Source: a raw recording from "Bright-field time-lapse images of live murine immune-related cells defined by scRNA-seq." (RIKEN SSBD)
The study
The depositors filmed single live mouse cells, then isolated each with an automated cell picker and profiled it by single-cell RNA sequencing, which gave its type. One set covers three cell lines (T cell, leukemia, hematopoietic progenitor); the other covers primary blood CD4+ T, CD8+ T and B cells.

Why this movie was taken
It is one of many recordings pairing a cell's appearance over time with its sequencing-defined type; it was not chosen for any event. This cell was assigned to the hematopoietic progenitor line; the lines were imaged as a mixture (inferred from the file name). Greyscale bright field, inverted microscope, 20x objective, one focal plane, no reporter: brightness is optical contrast and depends on focus. 30 frames, 1 min apart, 0 to 29 min. The field is 32 x 32 µm, enlarged 4x to 0.08 µm per pixel, with fixed contrast and no averaging. The crop appears re-centred on the cell in each frame (inferred), so travel cannot be measured. No treatment or control is recorded; medium, temperature and substrate are unknown.

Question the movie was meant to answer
No specific question is recorded; what do this cell's outline, size and internal texture look like over 29 min, and do they change?

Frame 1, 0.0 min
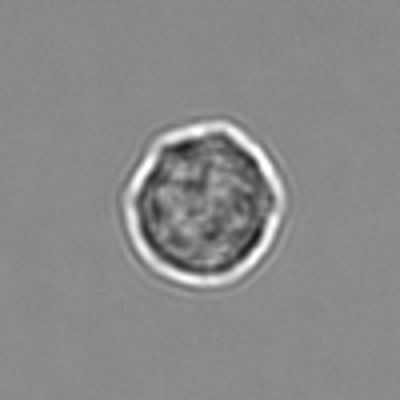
This is a single mouse hematopoietic progenitor-line cell, a type that normally grows unattached or loosely attached. From other work, such cells carry a large nucleus in a thin rim of cytoplasm packed with mitochondria, ribosomes and vesicles. Under the plasma membrane, an actomyosin cortex pulls the surface toward a sphere, while local actin polymerisation or weakened membrane-cortex attachment can push out ruffles or blebs. With no treatment recorded, the movie probes how this unprovoked balance plays out over 29 min, in a cell whose identity was later read from its RNA.

The cell is now compact and about 12 µm across, with an unbroken refractile edge and no spread lamella or long process, so it is probably rounded and weakly attached at most. Its cortex is not uniform: one half of the outline is smoothly curved, as tension would produce, whereas the other has several blunt corners joined by flatter stretches. These may be small ruffles or protrusions seen edge-on, though one frame cannot show whether they are active. The interior is mottled throughout, consistent with organelles and chromatin overlapping in one focal plane; no nuclear boundary can be assigned confidently. Nothing suggests a cleavage furrow, gross swelling or collapse, and the intact outline fits a living cell.

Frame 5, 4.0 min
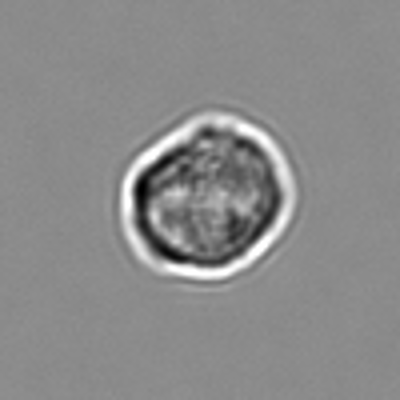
The cell's cortex is active: it pushes out and takes back broad, shallow protrusions within a minute or two, so the blunt corners seen at the start were not a fixed shape. At 2 min one flank swelled into a rounded lobe set off by a sharp notch. The refractile edge broke at the notch, and the lobe's rim was dimmer there and lay outside a pale inner arc, as a thin new bleb or ruffle beyond the body's own edge would look. A minute later the lobe was gone, the edge had closed, and a shallow dent lay on the opposite side; now a low, blunt bulge with mottled contents stands between flatter stretches of edge. Rolling of a loosely held cell may move these features around, but it would not easily explain the lobe and notch coming and going.

Probably actin polymerisation or local cortical weakening pushes the membrane out, and rebuilt actomyosin pulls it back. One-minute sampling cannot separate ruffles from blebs, which in other cells expand in 10-30 s and retract over 1-2 min (PMC4632591). No side keeps a lasting front, so the cell shows no stable polarity. Projected area rises by only about a tenth, which slight flattening could give, and the internal mottling rearranges every frame, through organelle movement, rotation or focus.

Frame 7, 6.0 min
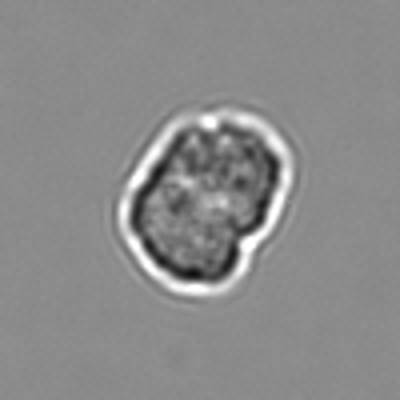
The progenitor now changes shape as a whole, lengthening into an uneven two-lobed form instead of only rippling at its edge. At 5 min one flank had a shallow dent below a blunt shoulder; by 6 min a sharp notch, about 1-2 µm deep, separates two broad lobes near that place, and the cell is roughly a third longer than wide. The bulge seen at 4 min broadened, and a smaller nick now marks that end. The outline lengthens by about 1 µm but narrows by only half as much, so the cell covers about 8% more area than a minute earlier. Redistribution of contents still fits if the cell also flattened or tipped; one focal plane cannot exclude slight swelling.

Local actomyosin contraction could pull the notch inward, or the cortex could hold there while weaker neighbouring regions bulge. The interior pattern can still be recognised after a turn of roughly 10-20° per minute in one direction since 4 min, so the cell is probably rolling slowly while it deforms, but so small a turn does not make a notch. The lobe beyond the notch looks finer-grained than the rest, perhaps cytoplasm with fewer large organelles, though focus could also produce this. A cleavage furrow is unlikely so far: the opposite flank has no matching indentation, and no separated chromosomes are visible. Whether the elongation lasts will show if polarity is emerging.

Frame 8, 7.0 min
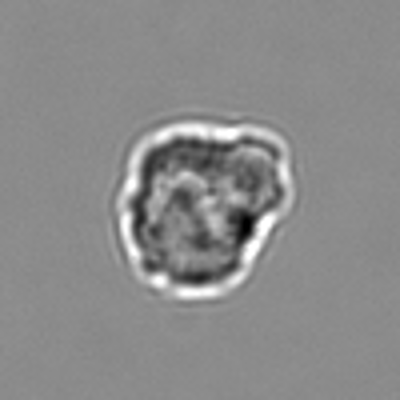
The progenitor loses its two-lobed form within a minute, but it does not become compact: it now spans about 15 µm along a diagonal, the longest it has been, with an irregular, many-cornered outline. The deep notch has opened into a flatter, slanting flank, which argues further against a cleavage furrow, since a furrow would normally deepen. Contraction there probably relaxed, or cytoplasm flowed back and pushed the indentation out. The interior has barely turned since 6 min, so the opening is a real change of shape and not mainly a roll.

The cortex is active elsewhere: a blunt lobe roughly 4 µm across now projects above that flank and gives the cell its extra length, and smaller nicks mark the opposite side. Inside the lobe, a faint arc runs parallel to the edge. It could be a membrane fold or old cortex left beneath a bleb, but an optical fringe would look similar. The very dark patch beneath the flattened flank may be crowded organelles or folded membrane; focus could also contribute. Projected area is almost unchanged from 6 min, so contents are probably being redistributed again.

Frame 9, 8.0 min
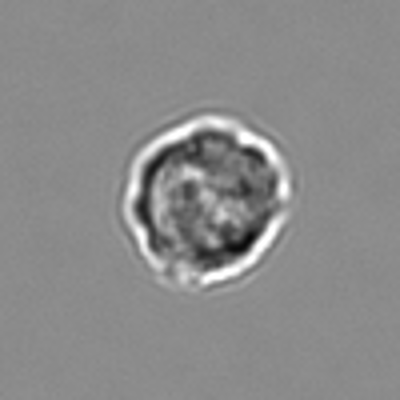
The progenitor rounds up: within a minute it draws in the blunt lobe, and the slanting flank beneath fills out to a gentle convex curve. The outline is more compact, about 13.6 by 11.8 µm, though still cornered, and its projected area falls by about 12%, as expected if cortical tension gathers the protruded cytoplasm back into a taller body. The interior pattern seems turned by about 20°, so rolling or tipping could also hide part of the lobe. With no indentation left on that flank, a cleavage furrow there is now very unlikely. The compact dark patch has become a crescent along the smoothed edge, which makes a membrane fold at the notch less likely; a steeper cell margin or displaced organelles would fit better.

Rounding has not silenced the cortex. A low peak rises at the top, and the refractile edge is interrupted in two places. Where a nick lay at 7 min it gives way to a pale, grainy patch about 2 µm wide, and at the end of the smoothed flank, below the withdrawn lobe, it fades over about 1 µm. These are probably thin ruffles or small blebs partly out of focus; rupture is unlikely, since the interior keeps its contrast and the cell has not collapsed.

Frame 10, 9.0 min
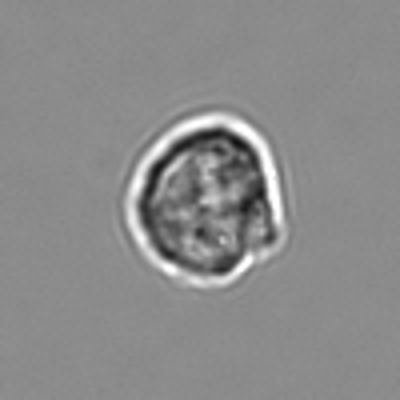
The progenitor's protrusive activity is now concentrated in one place: most of its outline has smoothed into a continuous curve, while a single blunt corner juts from the flank that had just rounded out, with a notch beside it. The grainy patch seen at 8 min is gone and the edge there has closed, though it is still dimmer in places, consistent with a retracted ruffle or bleb and further against rupture. The interior pattern best matches the previous minute after a turn of about 35°. A turn in that sense would carry the grainy patch away from the corner, but would bring to it the other, smaller break in the edge seen at the end of the flank. The corner probably grew from that weak spot.

A dark line separates the corner, roughly 3 µm across and paler inside, from the mottled body. This probably marks the body's edge or cortex, with few large organelles beyond it. The corner's straight side and angular tip fit an actin-supported ruffle or fold better than a pressure-inflated bleb, which is usually rounder, though one frame cannot settle this. The dark crescent has given way to a rim around most of the cell, favouring a steep margin or focus effect over displaced organelles.

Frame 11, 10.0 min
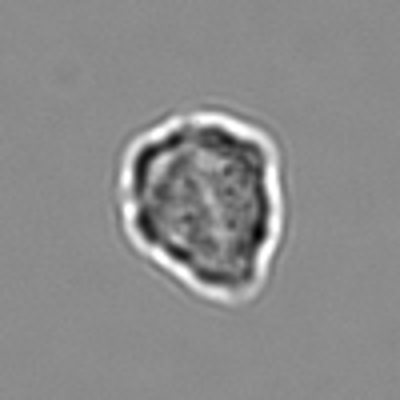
The progenitor's protrusive activity spreads around the cortex again, so its concentration in one corner at 9 min was brief and gives no sign of lasting polarity. The smooth curve has broken into blunt corners joined by flat or slightly dented stretches, and the sharp corner with its notch is gone. Near it, the body now tapers into a broad, blunt end with a shallow dent on one flank. No dark line cuts off this end and mottling runs into it, so cytoplasm probably flowed into the protrusion as the body's edge there shifted, although retraction beside a new bulge, or rotation, could look the same.

Patchy actomyosin tension, with weaker stretches bulging between, would explain the many-cornered outline. The dark rim is now broken into segments, further favouring local membrane slope over displaced organelles. The interior looks finer-grained, with several separate dark granules under 1 µm, possibly vesicles or mitochondria; a focus shift could reveal them without any internal change.

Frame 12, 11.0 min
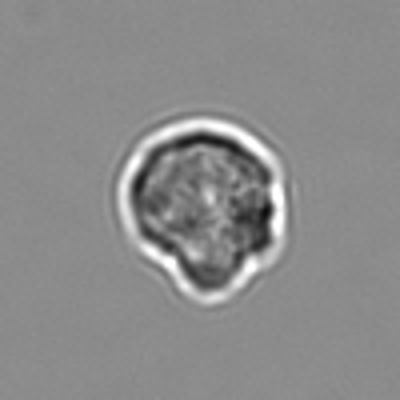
The progenitor now confines its main protrusion to one end: the rest of the outline draws into a smooth arc, while the broad taper seen at 10 min gives way to a rounded lobe about 5 µm across and 3 µm long, pinched on both sides at its base. Cortical tension probably gathered the many-cornered side and pushed cytoplasm through a weaker patch. The lobe's round tip, evenly grey with few granules, resembles a bleb more than an actin ruffle, although mottling reaches its base. It may be the old end reshaped, or a new bulge beside one drawn back into the blunt shoulder next to it.

Paired indentations might recall a cleavage furrow, but they set off only a small lobe, and no separated chromosomes are visible. Protrusions have favoured roughly this side since 9 min, so dismissing polarity at 10 min was perhaps premature, though rotation leaves this uncertain. A dark patch beside the shoulder could be crowded organelles or folded membrane.

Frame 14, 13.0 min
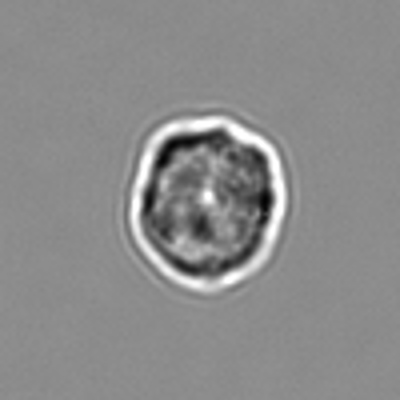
The progenitor takes back its lobe over two minutes, and the cortex becomes active at the opposite end. At 12 min the lobe had shortened to a squat stub about 2 µm high, still notched on both sides; now that end is a smooth, blunt curve. This stepwise shortening fits a bleb whose rebuilt actomyosin cortex pulls it in, which in other cells takes about 1-2 min (PMC4632591). The neighbouring body surface could also have relaxed outward and absorbed it. Loss of both notches makes a cleavage furrow there very unlikely.

The far end, smoothly rounded at 12 min, now has a flattened top, a blunt corner and a shallow dent, so the hint of polarity raised at 11 min weakens. The interior keeps its arrangement through this change, matching from 11 to 13 min after a turn of only about 20°, so the retraction is not an effect of a large roll. A dark patch near the old lobe persists from 12 to 13 min and may be clustered organelles. The bright central spot follows a pale streak that ran lengthwise through the cell at 12 min, so it may belong to an internal structure such as a nuclear fold or a gap between organelles, as well as to the cell focusing light.

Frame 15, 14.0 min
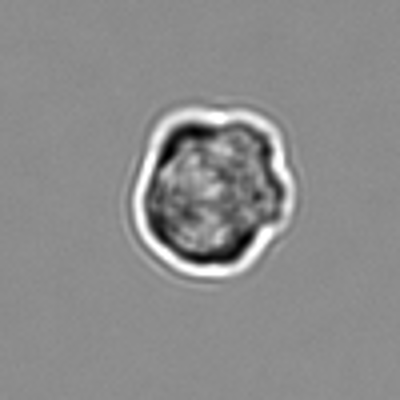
The progenitor's cortex pushes out again, now on a flank that was smoothly curved a minute ago: a blunt bulge about 5 µm wide but only 1-1.5 µm high stands there between a shallow dent and a sharper notch. The shoulder at the neighbouring, already active end has also rounded out, with a dent beside it. Small rotation could have shifted that dent from its position at 13 min, but would not readily create the flank bulge.

The bulge's mottled interior, including a dark granule near its base, suggests that organelle-bearing cytoplasm flowed in behind a weakened cortex. An actin-driven ruffle remains possible. The end that withdrew its lobe stays smooth, probably under restored tension. The cell is slightly shorter and wider with the same projected area, consistent with redistribution more than growth.

The interior arrangement that held from 11 to 13 min can no longer be matched: the bright central spot has faded into diffuse patches and the dark patch has weakened. The contents may have been stirred as the bulge formed, or the cell may have tipped or shifted in focus, so this frame does not show whether the patch was an organelle cluster.

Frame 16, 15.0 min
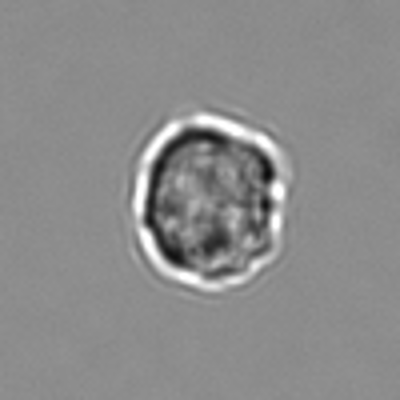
The progenitor draws most of its outline back under tension. The dent at the top has nearly flattened into a smooth arc, and the flank bulge no longer stands out from the now almost straight side. A small corner and notch lie further along, toward the end that had withdrawn its lobe. The two dents and the notch keep their order but all sit roughly 20-30° further round, so the cell may have rolled while its surface smoothed; separate retraction and new protrusion would also fit.

That previously smooth end now has an uneven, shallow swelling, with a paler zone 2-3 µm deep beyond a dark patch. It may be a weak bleb or ruffle holding few large organelles, with denser cytoplasm behind. The beaded edge along the flank suggests small membrane folds left as the bulge flattened, though focus could exaggerate them. Slight lengthening accompanies narrowing, so redistribution or rolling again fits better than growth.

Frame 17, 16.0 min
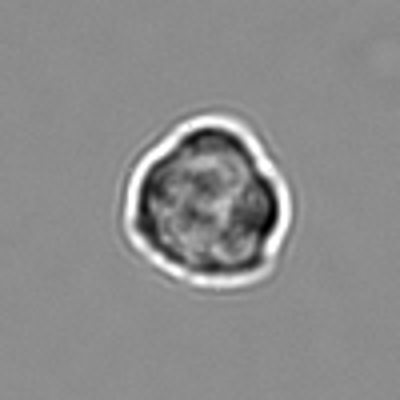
The progenitor's smoothing under tension ends within a minute: its cortex now bulges in several places at once, giving a blunt, three-lobed outline. The smooth top arc has become a lobe about 7 µm across and 2-3 µm high. The straight flank has rounded outward between a shallow dent and a notch, and the opposite shoulder is fuller. In-plane rolling alone cannot turn an arc and a straight edge into lobes, so real deformation is likely, though tipping could contribute. Weakened cortical patches probably bulge while tenser stretches hold the dents; the broad, rounded fronts suit pressure-driven bulging better than thin actin ruffles.

The beaded flank edge is now continuous, as if outward bulging had stretched small folds flat, although focus could do the same. The end swelling has lost its paler zone without drawing in much, so denser cytoplasm may have refilled it. Projected size changes little, again favouring redistribution, and no single front dominates. A pale arc beneath the top lobe might mark the inner body or nucleus, but this remains uncertain.

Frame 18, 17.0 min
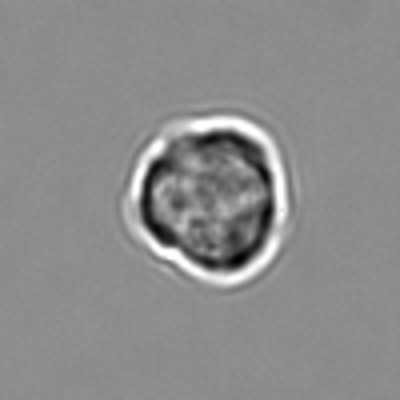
The progenitor gathers its lobes back under tension, ending the three-lobed form after about a minute. The top lobe merges into a broad curve, and the flank that bulged between a dent and a notch is now almost smooth. Cortical contraction probably drew in the bulges while the indented stretches relaxed outward. The slightly smaller projected outline fits this, though tipping could add to it. The pale arc beneath the top lobe has not persisted, which weakens its reading as a nuclear boundary.

On the opposite side the cortex stays active. Where a shallow dent separated the top lobe from the shoulder, the refractile edge is interrupted by a grainy grey patch about 2 µm wide, much like the one at 8 min. A faint band also lies just outside the shoulder, and a new shallow notch sits below it. These are probably thin ruffles or small blebs partly out of focus; the retained internal contrast argues against rupture.

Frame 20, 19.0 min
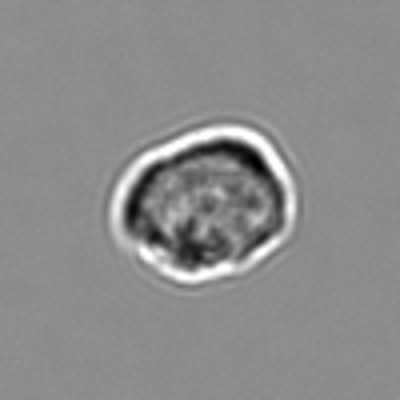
The progenitor goes from a compact, many-cornered form to a squat, elongated one, with most of the change between 18 and 19 min. At 18 min flat stretches joined several blunt corners, and the refractile edge had closed over the grainy patch, further evidence against rupture. The shoulder with the faint outer band was a small point then; now it is a broad, smooth lobe. Probably a thin ruffle or bleb there filled with cytoplasm as the cortex tightened across the other axis: the cell is longer along one axis and shorter across it, so redistribution or tipping fits better than growth.

Beneath that lobe, a sharp notch and a shallower one bound a low bulge about 8 µm wide. Behind it lies a branched dark patch about 4 µm across, absent at 18 min. Such rapid appearance suggests surface folds seen face-on as the membrane buckles, though gathered organelles or focus remain possible. Both notches lie on one flank, so they do not form a cleavage furrow.

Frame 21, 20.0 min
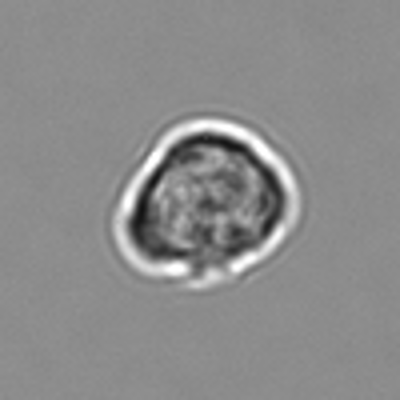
The progenitor keeps the length it gained at 19 min, about 14 µm, but fills out across it by about half a micrometre or more, so its squat form becomes a blunt, rounded triangle. The top rises into a dome between two flattened flanks, and the lower shoulder fills into a smooth lobe, erasing the sharp notch beside it. Outline and interior both match the previous minute better after a turn of about 20-30°, so a small roll probably contributes to the change. The projection is only slightly larger, which flattening, tipping or redistribution of cytoplasm could give.

The low bulge between the notches has mostly merged into the body, leaving a protrusion about 3 µm wide. There the refractile edge is interrupted, and grainy grey material runs from the interior to a faint outer cap. This is probably a small bleb filling through a weakened cortical patch, or the last of the old bulge being withdrawn; a ruffle out of focus could look similar. Comparable gaps at 2, 8 and 17 min soon closed, and the interior keeps its contrast, so rupture is unlikely. The branched dark patch has largely dispersed, favouring transient folds or focus over a stable organelle cluster.

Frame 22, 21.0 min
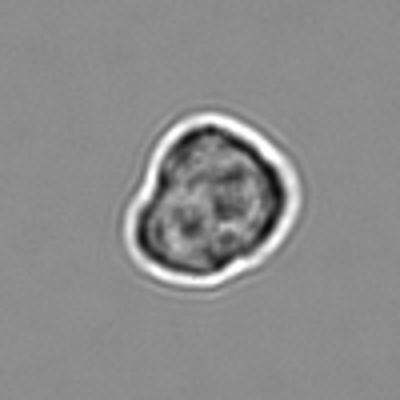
The progenitor fills out the small protrusion open at 20 min and pinches the body above it, trading its triangular outline for an uneven two-lobed one. The grainy gap is now bounded by a continuous refractile edge, level with where the faint outer cap lay. Cytoplasm therefore probably filled a bleb and merged it with the neighbouring shoulder as a new cortex formed, rather than the bulge being withdrawn. A ruffle returning to focus could look similar, but rupture is again unlikely.

The flank that was nearly straight now has a dent about 1 µm deep, probably from local contraction, while the dome above it bulges. With a shallower dent across the cell, it sets off a broad lobe. This pair could suggest a furrow, but the waist is still roughly 9 µm wide, no separated chromosomes are visible, and earlier indentations reversed within minutes.

The fine mottling has become several dark patches 1-2 µm across, perhaps clustered organelles or simply a different focal level.

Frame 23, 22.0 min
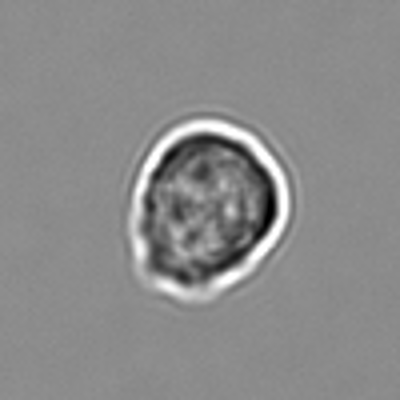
The progenitor undoes its two-lobed pinch within a minute but stays elongated, now egg-shaped and about 13.9 by 11.3 µm. The dent on its flank has filled out to a nearly straight edge and the shallower one opposite has flattened, so the waist was not a cleavage furrow but another passing constriction. Length has stayed near 14 µm since 19 min while the details of the outline changed, so the stretched shape outlasts each notch and lobe. Projected area hardly changes. That fits cytoplasm moving back from the lower lobe into the body as cortical tension evens out, though tipping could contribute.

The dome and the side away from the dent are now smoothly curved, while the lower lobe's smooth front has become a narrower, uneven end. Its refractile edge is beaded and dimmer, with small corners about 1-2 µm across. The membrane is probably crumpling there as the lobe retracts, as retracting blebs in other cells wrinkle (PMC4632591); new small ruffles or blebs, partly out of focus, could look similar.

The larger dark patches have given way to finer mottling, which weakens the idea of lasting organelle clusters.

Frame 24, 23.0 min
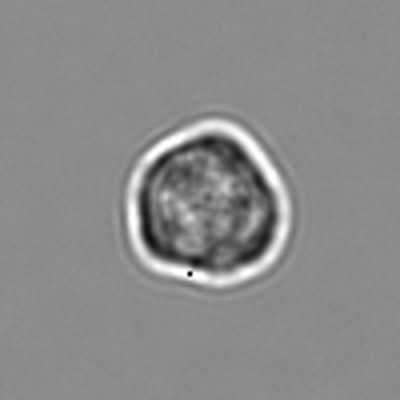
The progenitor finishes drawing in its crumpled end and becomes almost as wide as it is long. The beaded, dim stretch of edge has given way to a smooth, continuous refractile border. This supports membrane crumpling during retraction at 22 min, although small ruffles pulled back or returning to focus could look the same. The cell is about 1 µm shorter and slightly wider, so cytoplasm probably flowed back into the body as the cortex tightened there.

Tension remains uneven: the smooth dome has become a blunt peak between two flattened flanks, giving a rounded pentagon. Where the lower end withdrew, a low swelling about 3 µm wide remains beside a slight dent, with a paler interior bounded by a dark arc. It could be a lobe remnant or a new shallow bleb. The sharp black dot on the edge nearby is probably a saturated-pixel artefact, not a granule.

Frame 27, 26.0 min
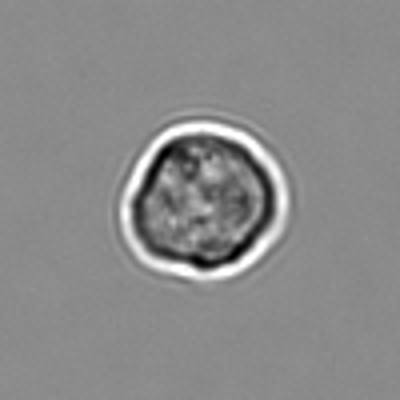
The progenitor stays compact over these three minutes while its cortex goes on reshaping it locally, mostly by a micrometre or less; the deep pinches and large lobes seen earlier do not return. At 24 min the low swelling at the withdrawn end had merged into a smooth curve, while two small notches opened on the opposite upper flank. A minute later the dent beside the dome had filled, and the neighbouring side was a blunt corner with a beaded edge, probably membrane folded by local contraction. Now that edge is continuous and the side is a broad, rounded shoulder, as if cytoplasm had refilled it and flattened the folds, although focus or rolling could contribute.

Flatter stretches still separate rounded corners, and a small step has appeared at the lower end, so tension remains patchy and no stable front has formed. A ring-like dark structure 1-2 µm across, near a dark patch seen at 25 min, could be a vesicle or clustered organelles. The black dot was gone by 24 min, supporting an artefact.

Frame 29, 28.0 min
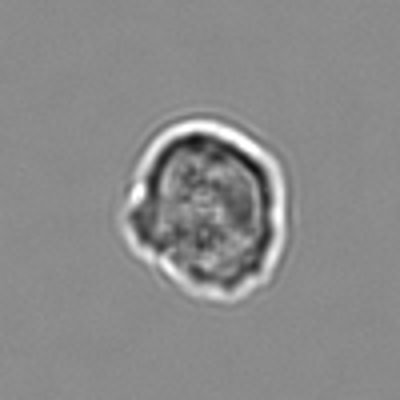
The progenitor's rounder spell ends: by 27 min its body has drawn away from the edge on one side, and at 28 min its lower end extends by about 1.8 µm. At 27 min a broad crescent lies outside a dark arc that continues the curve of the mottled body, while the rest of the outline smooths. The cell was no wider than at 26 min and its projection was among the smallest of the movie, so the crescent may be a space opening as the body contracts beneath the membrane as much as an outward push. By 28 min it is a smaller, angular corner with few granules, notched on both sides and dim at its tip. A bleb that lifted off the body's cortex and is being reshaped would fit, as would an actin-rich ruffle or fold.

The lower end now has a dimmer, scalloped edge, and projected area has risen by about 13%. Because that end has just lengthened, small new blebs or ruffles fit better than the retraction wrinkles proposed at 22 min, although tipping or focus could contribute. A broad dark patch stays beside the opposite flank throughout, perhaps clustered organelles or part of the nucleus, and argues against a large roll. The ring-like structure cannot be followed reliably.

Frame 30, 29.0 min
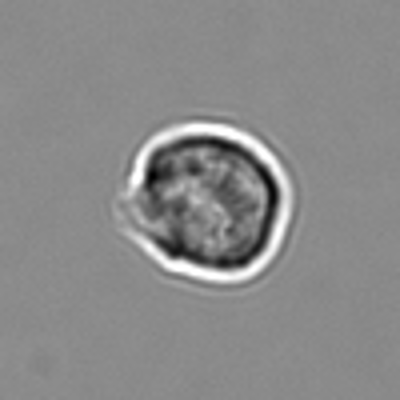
The progenitor withdraws its lower end within a minute and concentrates its activity in the lateral corner. The scalloped edge becomes a smooth refractile curve, and the cell is about 1.6 µm shorter; it is wider only if the faint tip of the corner is counted, and its projection falls by about 8%. Tightening cortex there probably drove cytoplasm back into the body and perhaps toward a weaker lateral patch, though tipping could contribute. The dark patch near the opposite flank remains recognisable, arguing against a large roll.

The corner now tapers into a faint tip, with the bright edge interrupted for about 3 µm and a pale line running inside it. This could be a new bleb beyond older cortex, or a thin ruffle out of focus. Either way the corner has not simply been pulled in. Similar gaps closed earlier and interior contrast persists, so rupture is unlikely, but the movie ends before closure can be checked.

Over 29 min, the cell's shape kept changing without a clear lasting increase in size, stable front or division.

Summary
A progenitor of this kind balances an actomyosin cortex that rounds it against actin growth or local cortical weakening that pushes the membrane out. Here that balance never settled, although the cell stayed about 11-15 µm across. It pushed out and withdrew shallow bulges from 0 to 4 min, lengthened into two lobes at 6 min, was longest at 7 min, and drew together by 8 min. A single corner dominated at 9 min, then a lobe at 11 min that shortened and was gone by 13 min. It took a three-lobed outline at 16 min and stretched at 19 min to about 14 µm, staying elongated through a pinched form at 21 min until 22 min. It was rounder from 23 to 27 min, before its lower end extended at 28 min and a faint-tipped corner formed by 29 min. The interior pattern could be followed for part of the time, turning perhaps 80° from 4 to 9 min and little from 10 to 13 min, so the cell probably rolled while it deformed. Cytoplasm probably moved between bulges and body; blebs fit many of these events, but ruffles, rolling and focus remain possible. No stable front or division appeared.

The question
Mostly answered for outline and size, less so for texture. The outline changes clearly and repeatedly: many-cornered at 0 min, smooth with one corner at 9 min, beaded along a flank at 15 min, two-lobed at 21 min, and rounded with an interrupted edge at 29 min. Projected area fluctuates by about 10% either way without a lasting trend, whereas that of a smooth, quiet cell of the same line, recorded the same way, varies by under 3%; volume cannot be measured in one focal plane. Internal texture also changes, from fine mottling to larger dark patches at 21 min and back to finer mottling at 22 min. It holds its arrangement for a few minutes at a time but often cannot be matched from one minute to the next, and no nuclear boundary was reliably identified. Three other cells of this line show how variable the type is: one stays round and smooth, and two are more elongated for most of their recordings, so this cell lies between them.

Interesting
1. The refractile edge was interrupted at 2, 8, 17 and 20 min, each time mostly closed at the next sampled minute, and again at 29 min. These could be new blebs gaining a cortex, or ruffles. One break at 8 min probably lay where the corner formed at 9 min. Recurrence is fairly certain; mechanism is not. Fast 3D imaging of membrane, actin and myosin reporters would distinguish them.

2. Notches set off large lobes at 6 and 21 min, and both opened within a minute, while the lengthened body outlasted them, to 7 and 22 min. Transient actomyosin contraction could explain the notches without cytokinesis, and slower whole-cell tension the lengthening. I am confident of the reversal, moderately so of contraction. Myosin and DNA reporters, plus ROCK or myosin II inhibition, would test it; tracked fiducials would expose rolling.

3. The cell was nearly round from 23 to 27 min, after four elongated minutes, yet its edge kept moving about as much per minute as in several other stretches, such as 11 to 14 min, and more than in the quiet cell. Large-scale shape and local edge activity may therefore vary separately, but one spell could be chance; confidence is low. Longer recordings of many cells, with RhoA activity and 3D shape measured together, could show whether such spells recur.

